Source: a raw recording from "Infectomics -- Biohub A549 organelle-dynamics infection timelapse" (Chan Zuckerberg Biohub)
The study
Live A549 human lung adenocarcinoma cells carrying fluorescent reporters are filmed in 3D on the Mantis label-free and light-sheet microscope under three conditions: uninfected, dengue virus (MOI 5) and Zika virus (MOI 5), 81 fields each. The collection pairs organelle markers with label-free imaging over time.

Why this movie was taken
It is one uninfected control field (well B2; no virus or vehicle added), not selected for any event. Left: fluorescence, green = CAAX-mScarlet (plasma membrane), magenta = H2B-IFP (nucleus). Right: label-free phase of the same field, one plane. There are 11 frames, 120 min apart, from 5 h to 25 h after the other wells were infected (taking the archive's 'hours post perturbation' as the first frame). Scale 0.260 µm per pixel. Fluorescence is a projection that may not span the cells' whole depth, shown with gamma 0.7 and fixed contrast; the brightest parts can saturate. There is no added correction for bleaching, drift or focus. The 2 h interval can miss short events. Fields of one well can overlap, so they are not independent replicates.

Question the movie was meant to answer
How do the shape, position, number and membrane and nuclear appearance of uninfected cells behave over these 20 h, as a baseline for the infected wells?

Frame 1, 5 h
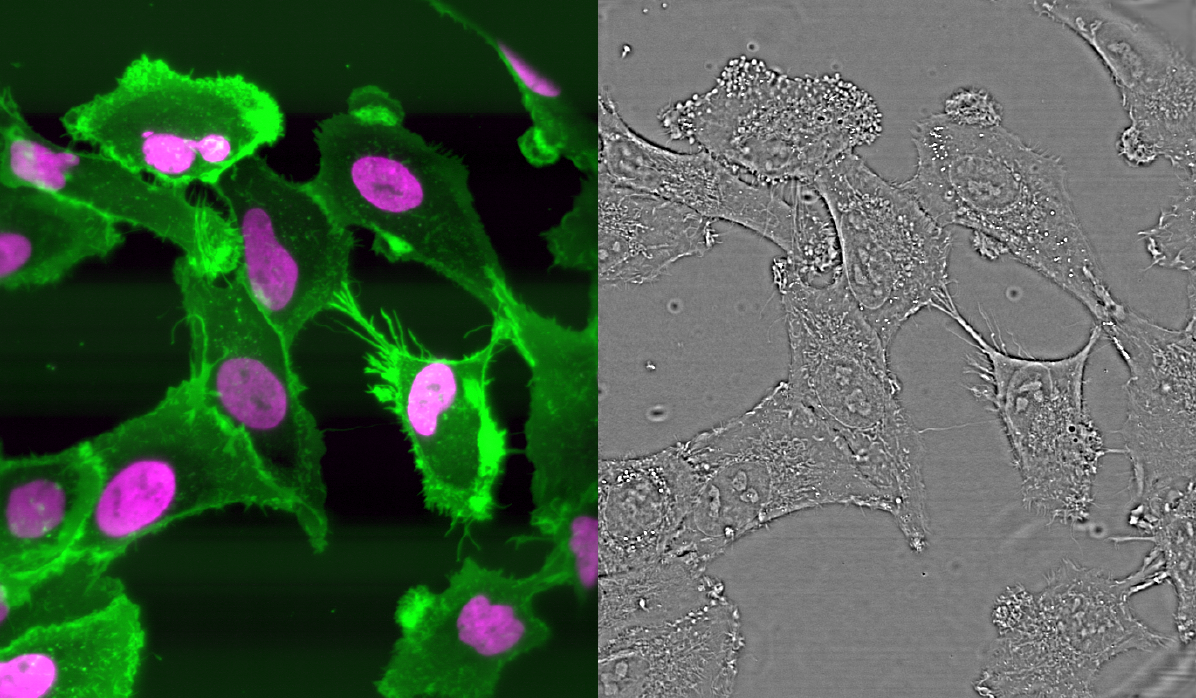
These are A549 cells, a lung adenocarcinoma line with alveolar type II features, growing here as a sparse, loosely connected sheet. CAAX-mScarlet carries a lipid anchor that holds it mainly on the inner face of the plasma membrane, so folds, ruffles and stacked protrusions read brighter than flat membrane. H2B-IFP marks chromatin. Such cells normally spread, crawl by actin-driven protrusion, hold and release their neighbours, and divide roughly once a day. With no virus added, this field shows how much of that turnover is ordinary, before any change in the dengue or Zika wells is blamed on infection.

At 5 h the cells are well spread and attached. All clearly visible nuclei are in interphase: H2B fills them diffusely, with dark gaps that match nucleoli in phase, and no cell is rounded with condensed chromosomes. H2B level varies between cells, probably from uneven reporter expression. Ruffled edges suggest active protrusion, while the taut fibres between one compact cell and its neighbour are probably retraction fibres or adhesive bridges. One granule-rich cell has two nuclear lobes joined by a narrow neck, plus a small bud; this could reflect faulty chromosome segregation or nuclear deformation, so irregular nuclei already exist without virus.

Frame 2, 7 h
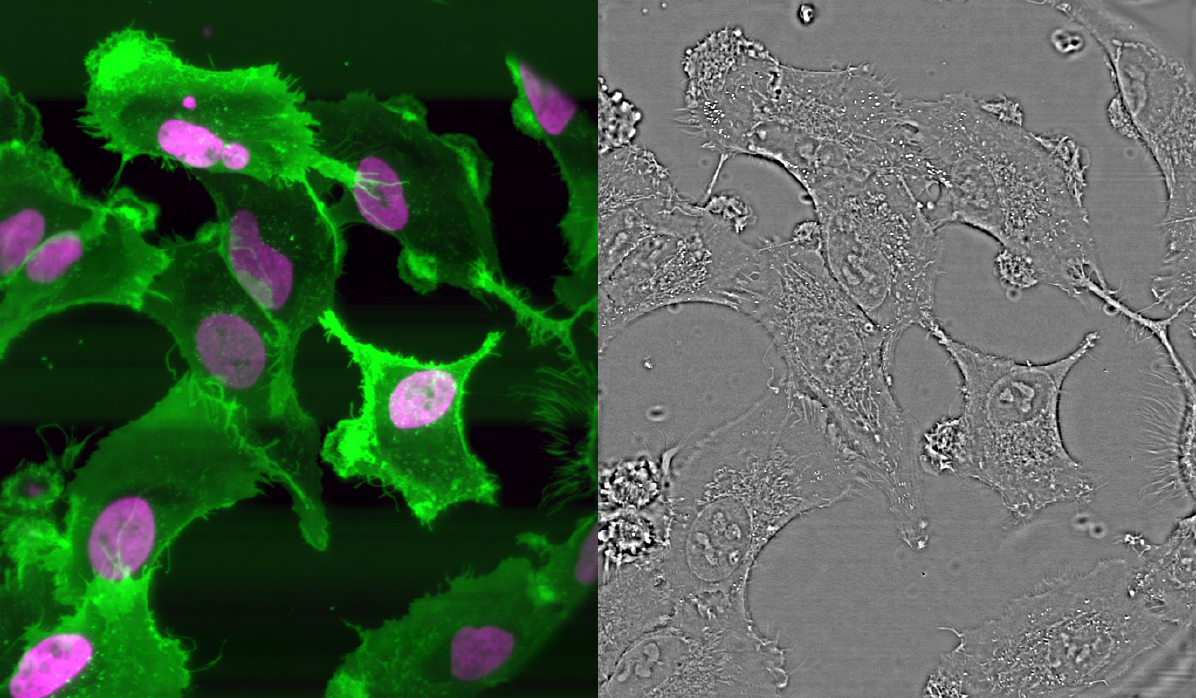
A cell at the left edge has just divided. At 5 h it was a compact interphase cell with one broad nucleus; in its place sit two equal, rounded, rough-surfaced cells about 13 µm across, each with a small H2B mass, the two masses roughly 11 µm apart. Two matching masses in two similar cells fit sisters just after cytokinesis better than dying cells, although much of their chromatin may lie outside the projection of such tall cells.

Elsewhere the sheet is exchanging contacts by crawling and retraction. The compact cell has lost its fan of long fibres and its attachment on the opposite side. It now spreads between pointed anchors with concave edges, the shape expected of cortical tension pulling between adhesions, and a large ruffle marks new protrusion. Its nucleus has gone from bent to oval, so the earlier indentation was probably mechanical and reversible. The neighbour beyond it has withdrawn, leaving a comb of fine retraction fibres.

The cell with the lobed nucleus has stretched and sent a branched, CAAX-rich protrusion across its neighbour in projection. Its two lobes remain joined, arguing against a division about to finish, while a separate H2B spot now lies away from them. This is probably the earlier bud, making a micronucleus plausible.

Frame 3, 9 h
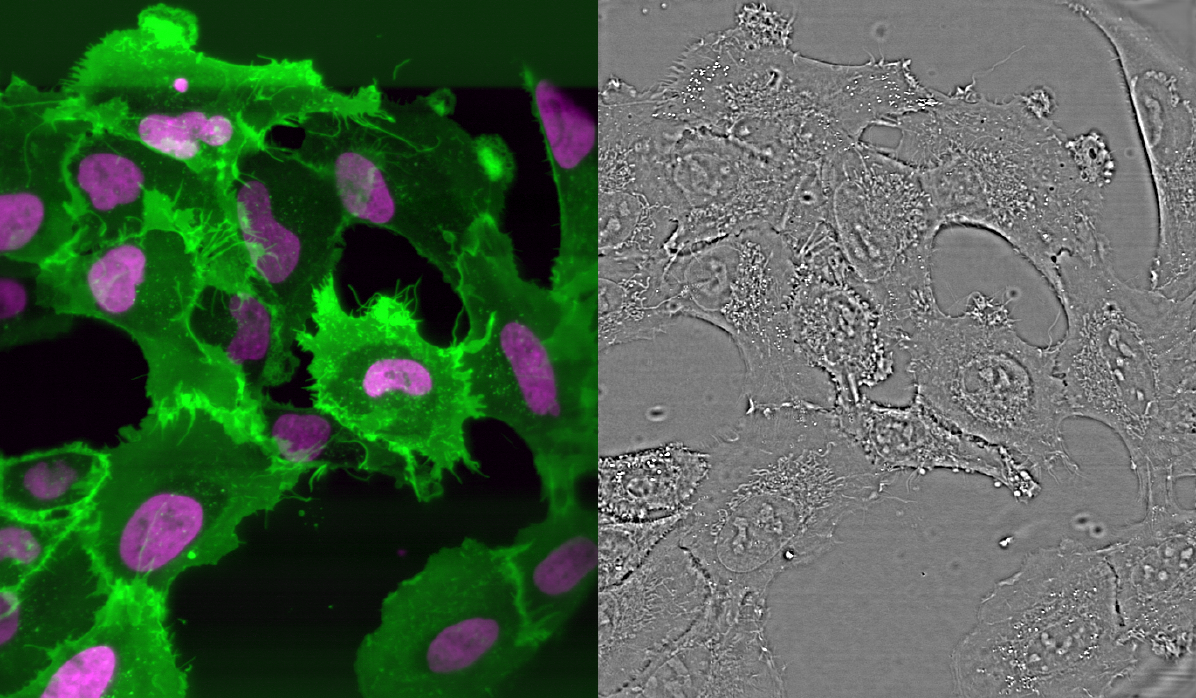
A cell in the middle of the sheet has probably divided. Its single oval, dim nucleus is gone, and two smaller, equally dim, indented nuclei lie nearby, in thick, granular cells joined by fine strands in phase. These look like early-G1 daughters still flattening, with mitosis itself falling between frames; migration of two unrelated cells is less likely.

The left-edge pair that was rounded at 7 h has respread as two elongated cells outlined by CAAX, with intact, similarly dim nuclei of roughly 90 to 110 µm², about half the area of the nucleus present there at 5 h. That recovery confirms division rather than death.

Cells from the left have crawled in and closed most of the gap beneath the lobed cell, with CAAX-rich ruffles and fibres lying over their neighbours. The compact cell has lost its pointed anchors and spread all round behind a fringe of filopodia, meeting a newly arrived neighbour. Its nucleus is now kidney-shaped, supporting reversible deformation. The lobed nucleus remains joined and its separate H2B body persists, strengthening the micronucleus reading.

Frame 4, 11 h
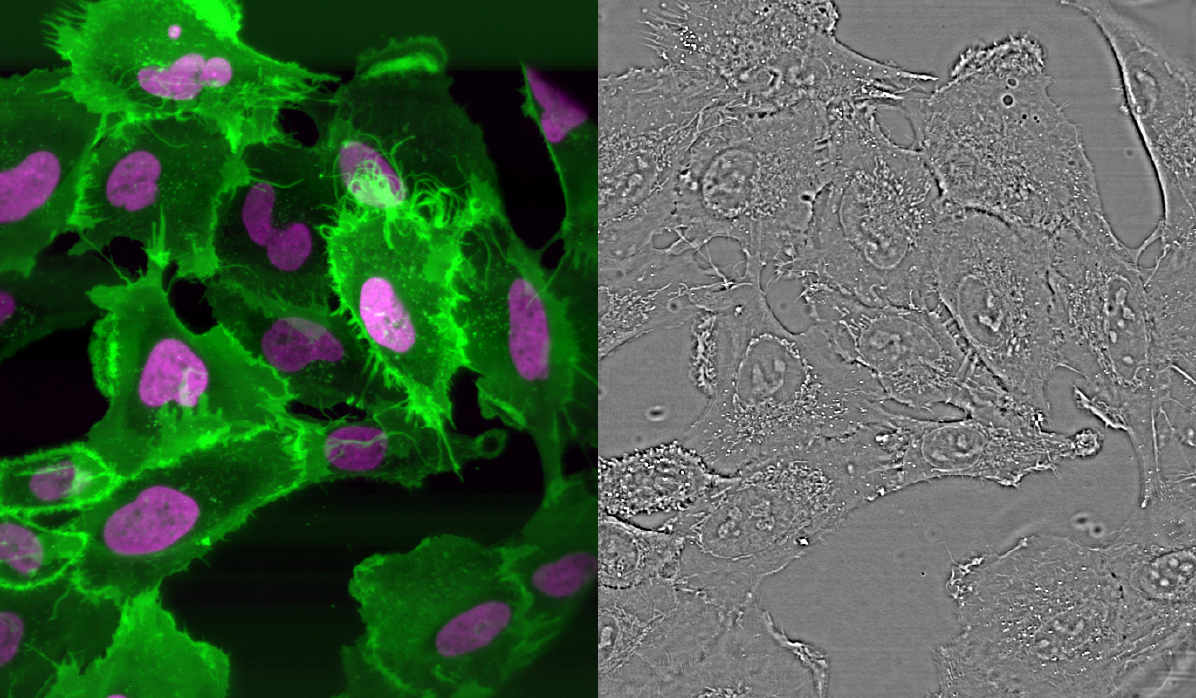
The probable post-mitotic pair is completing its spread: both cells, thick and granular at 9 h, are now thin enough for phase to show clear nuclear outlines and internal structure. Their nuclei remain similarly dim and have become broader or smoother, supporting the early-G1 reading, although the division itself was never seen.

The compact cell has crawled into the gap above it, probably by actin-driven protrusion, and now throws long, curled CAAX-rich processes over its neighbour's nucleus. Its own nucleus has straightened from kidney-shaped to elongated, again reversibly. The neighbour has extended a broad lamella with a ruffled front toward open space. Elsewhere, a cell has crawled away from the upper sheet, opening small gaps bridged by membrane tethers, so contacts are lost as well as made.

A dim nucleus between these cells has gone from bent to deeply bilobed without the cell rounding or condensing its chromatin. A folded nucleus is likelier than division, though two touching nuclei remain possible.

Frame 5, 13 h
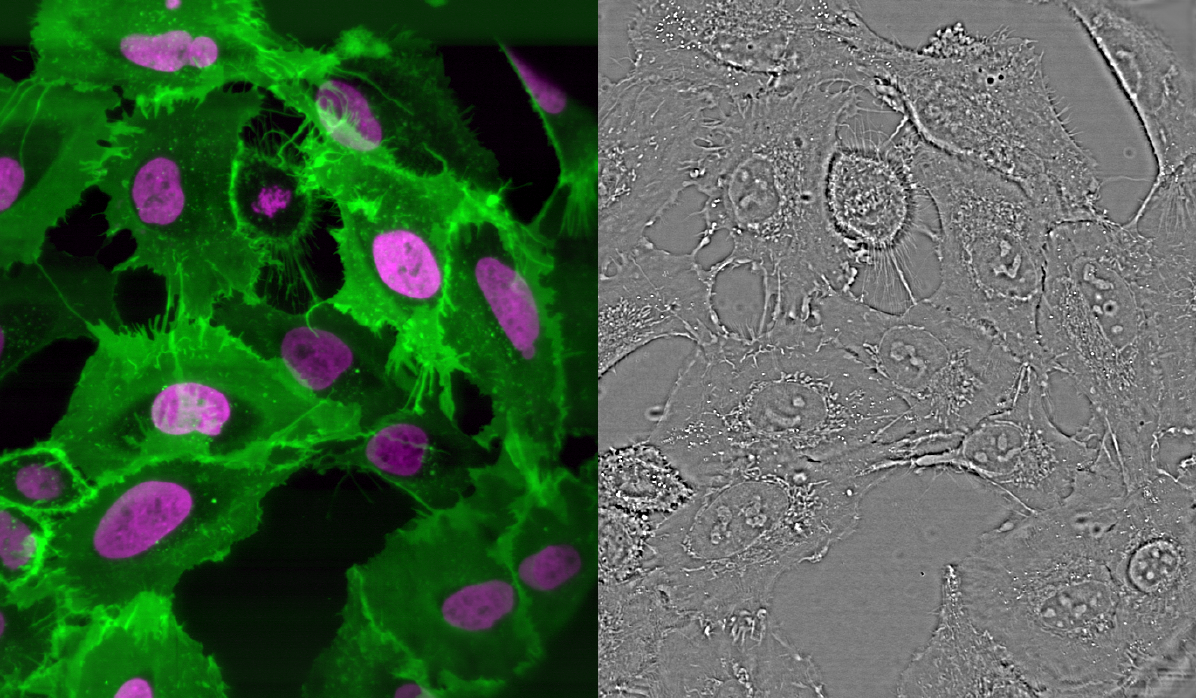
The cell with the deeply bilobed nucleus has entered mitosis, the first clear mitotic figure in this field. Its H2B now forms one compact, rough-edged mass without a nuclear outline, and the cell has rounded up, so it is probably in prometaphase or early metaphase. The smooth body without blebs argues against apoptosis, although the projection may miss some chromatin in so tall a cell. In other adherent cells, actomyosin tension and internal hydrostatic pressure drive rounding [PMC4148660], and retraction fibres preserve anchorage; here fine CAAX-positive fibres radiate to its former footprint, and gaps open around it. At 11 h it was therefore probably in late G2, and its two lobes, whether one folded nucleus or two, have entered a single mitosis.

The probable daughters of the earlier mid-sheet division now have rounder, still dim nuclei, consistent with continued G1 spreading. The compact cell has lost most of its curled processes to a broad ruffled margin, and its nucleus has widened, probably as it flattens.

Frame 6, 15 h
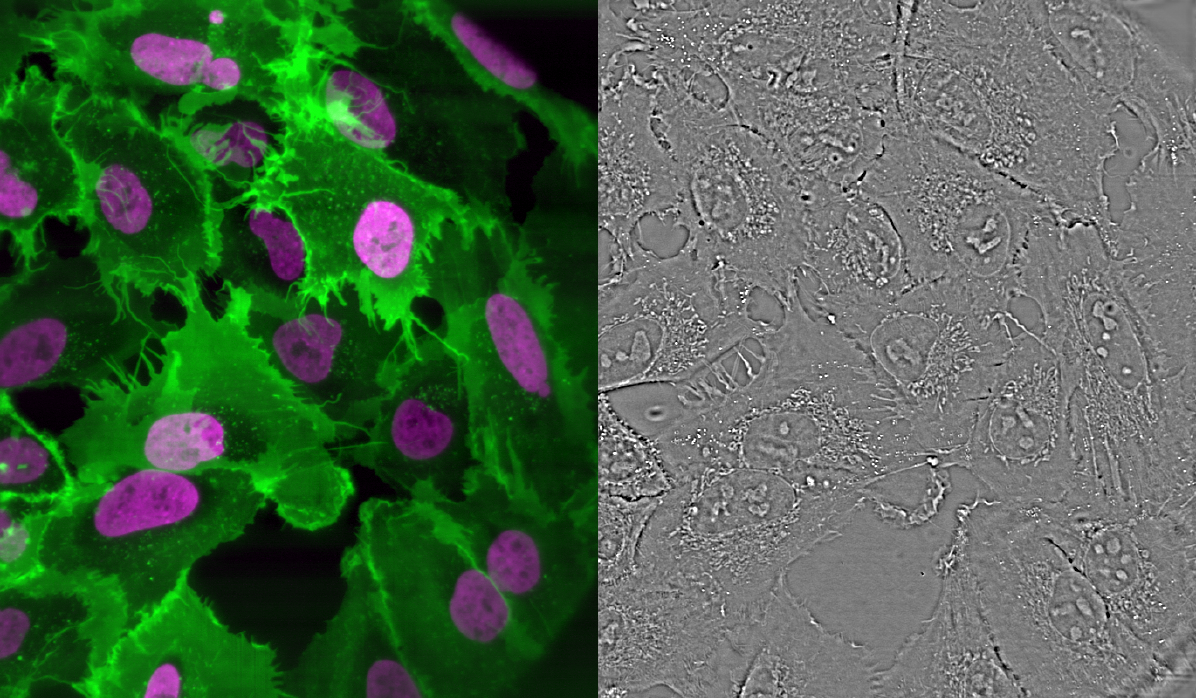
The mitotic cell has very probably completed division within these two hours. Its rounded body and condensed H2B mass are gone, and two similarly dim, diffuse nuclei of equal area, about 180 µm² each, lie on opposite sides of its former position. Phase already shows nucleolus-like structures in both and no thick, rounded body around either, so the daughters have decondensed their chromatin, rebuilt nuclei and largely respread. Anaphase and cytokinesis fell between frames. The outcome looks bipolar, with no obvious bridge or micronucleus, although overlying CAAX-rich folds hide part of one nucleus. Their bent, indented shapes match those of the mid-sheet pair at 9 h, strengthening that earlier inference of division.

The gaps opened by rounding have mostly closed as the daughters respread and neighbours extend into them. Below, the cell with the membrane-covered nucleus has pushed out a broad pointed lamella, while a rounded, ruffle-edged lobe without a nucleus, probably part of the same cell, enters the lower gap. The lobed nucleus stays joined, with a separate H2B body nearby, so that abnormality is long-lived.

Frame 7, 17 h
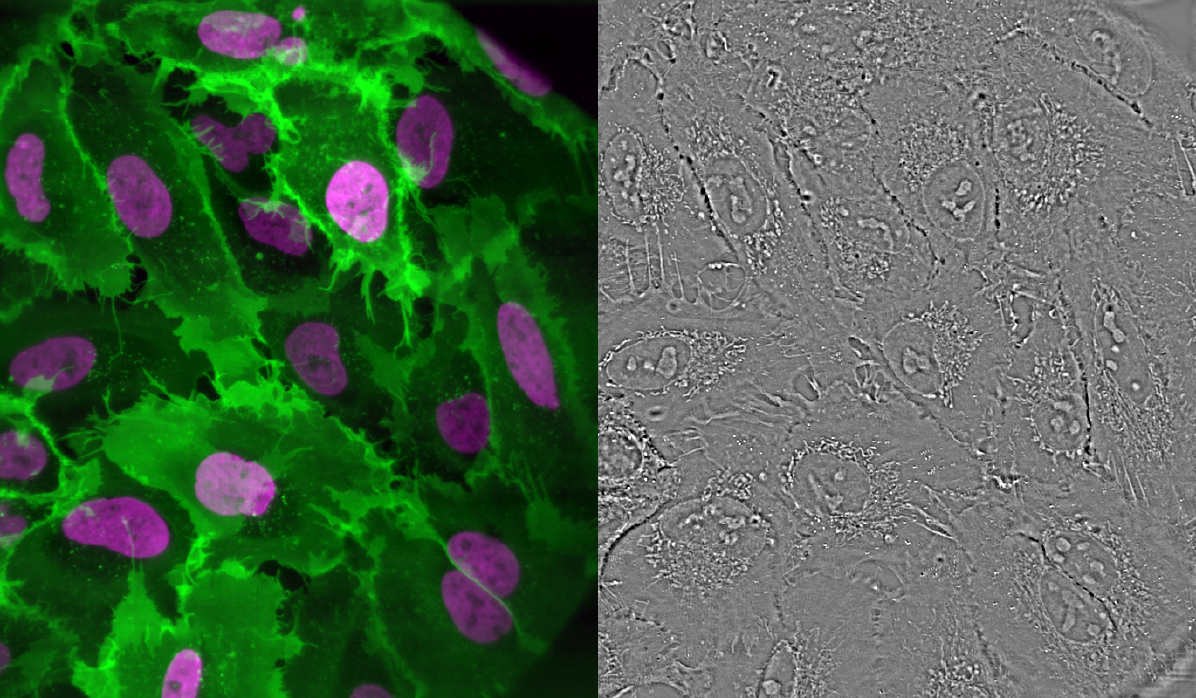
The sheet has closed its largest gap by cell spreading and crawling, with no mitotic figure in view. The cell with the membrane-covered nucleus has withdrawn its pointed lamella and shifted, nucleus included, toward the open space, where its ruffled lobe had led, while the cell below met it with a broad ruffled front. This looks like a reversal of polarity, perhaps because free substrate favours protrusion.

One probable daughter of the 13 h mitosis now has a deeply notched nucleus, like its mother before division. Nuclear folding so soon after mitosis modestly favours one folded maternal nucleus over two. The lobed nucleus moved about 18 µm with its separate H2B body following, strengthening the micronucleus reading. At lower right, two nuclei are now tightly crowded with a CAAX-rich border running between them. They lay about 34 µm apart at 9 h and have converged since, so they belong to two separate cells pressed together by migration, not to one binucleate cell.

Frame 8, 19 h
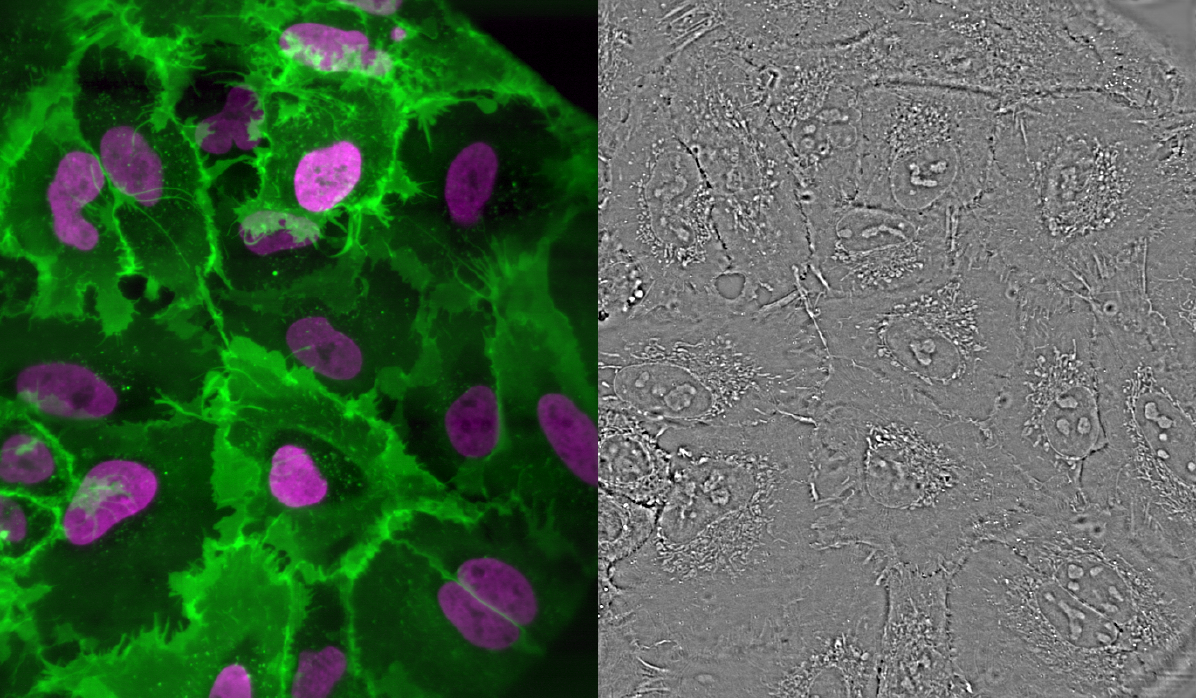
No cell is in mitosis; the sheet is tightening and redistributing its contacts as cells crawl past one another. The broad cell in the lower centre has moved its nucleus about 16 µm sideways and exchanged its spread, fringed outline for concave edges and arms along its neighbours. Its nucleus has shrunk in outline by about a third but stays diffuse, so contraction or a taller cell body is likelier than chromatin condensation. The gap beneath it has largely closed, with more continuous CAAX-rich borders there.

The brightest-H2B cell has withdrawn most of its long lower processes, while its ruffled edge covers more of one probable daughter's nucleus from the 13 h division. The other daughter's nucleus remains deeply notched but reshaped, supporting folding. The lobed nucleus has travelled about 22 µm, and a small H2B body again lies close by.

The crowded lower-right nuclei now almost share one outline. They were well apart hours earlier, and the CAAX-rich line still crosses between them and extends outward, so these are two cells pressed together at their border rather than one folded nucleus.

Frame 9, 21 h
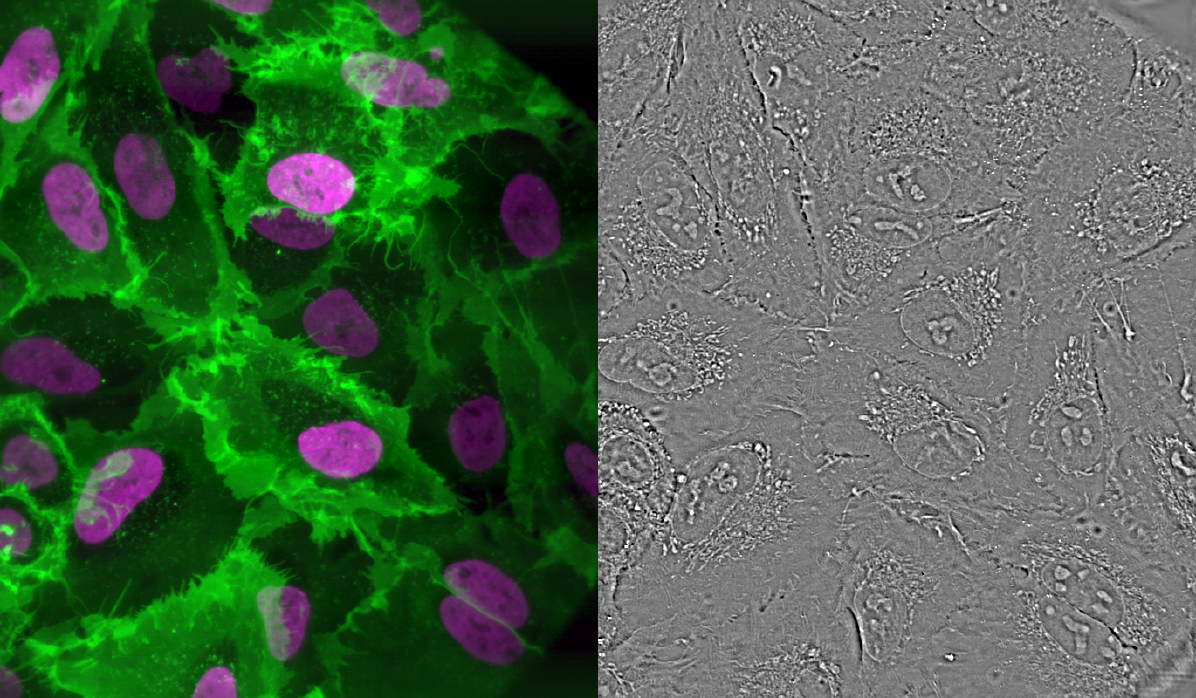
No cell is in mitosis, and the interval is spent on crawling and respreading. The lower-centre cell has carried its nucleus about 14 µm further, and that nucleus has broadened from compact to oval while its chromatin stays diffuse. This supports the 19 h reading of temporary contraction or a taller body rather than condensation. The brightest-H2B cell's nucleus has likewise widened and rotated, and its ruffled edge has retreated to a fringe along the neighbouring daughter's nucleus, so this overlap is reversible. The other probable daughter has moved roughly 15 µm with its nucleus still notched.

The small gap on the left has closed, probably by spreading of the cells around it. The lobed nucleus has moved again, about 18 µm, and a small H2B body remains nearby, so the micronucleus reading holds.

The crowded lower-right nuclei keep two distinct outlines with facing flattened sides, and the CAAX-rich line runs between them and beyond. The two cells have stayed pressed together for several hours without merging or separating.

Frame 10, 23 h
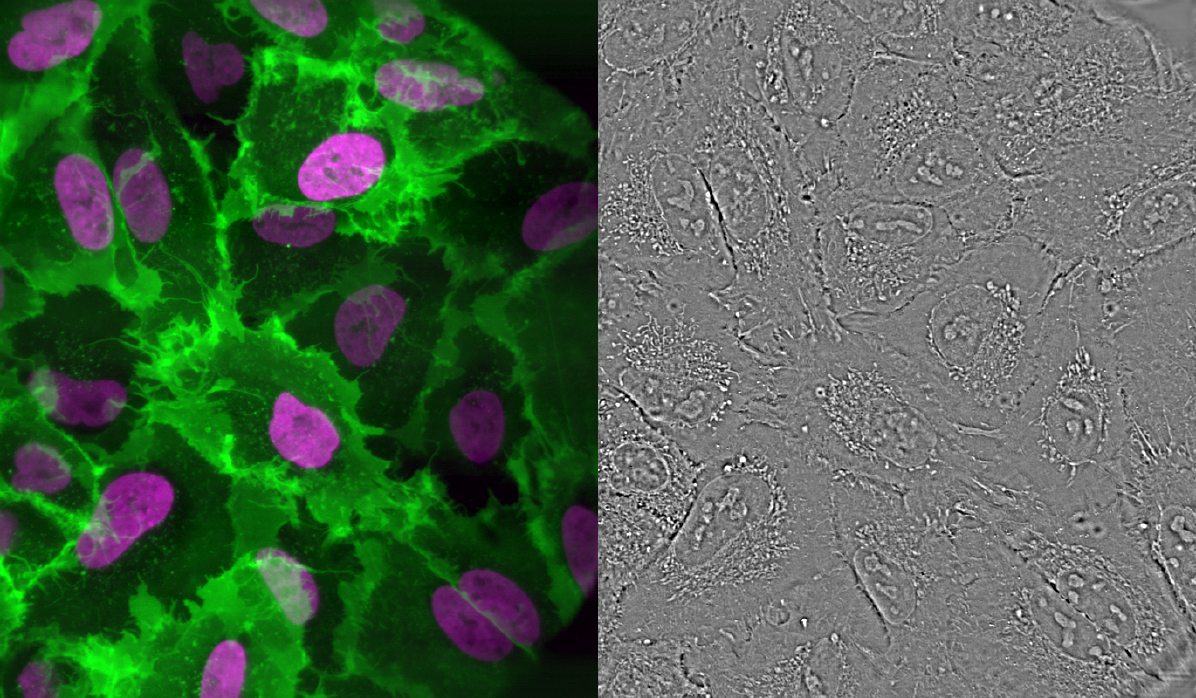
No cell is in mitosis, and the sheet keeps rearranging by crawling, with forces reshaping nuclei as they move. The lower-centre cell has carried its nucleus about 11 µm toward a dense cluster of curled CAAX-rich ruffles. The nucleus now has a beak on that side and notches, but its chromatin stays diffuse. The cytoskeleton is probably pulling or squeezing it as the cell moves; fixed lobulation is less likely, since it was a smooth oval two hours ago.

At upper left, two nuclei now lie side by side with a CAAX-rich border between them and a matching dark line in phase, so neighbours can become tightly apposed by migration alone, as the two lower-right cells did earlier and remain. The lobed nucleus persists with its separate H2B body still beside it, now much fainter. The body may have moved partly out of the projection or lost H2B; its earlier brightness does not decide which.

At the left edge, the compact granular cells with small dim nuclei are flattening further. They are the sister pair first seen rounded at 7 h, followed in place since, so these daughters have taken some 16 h to spread this far.

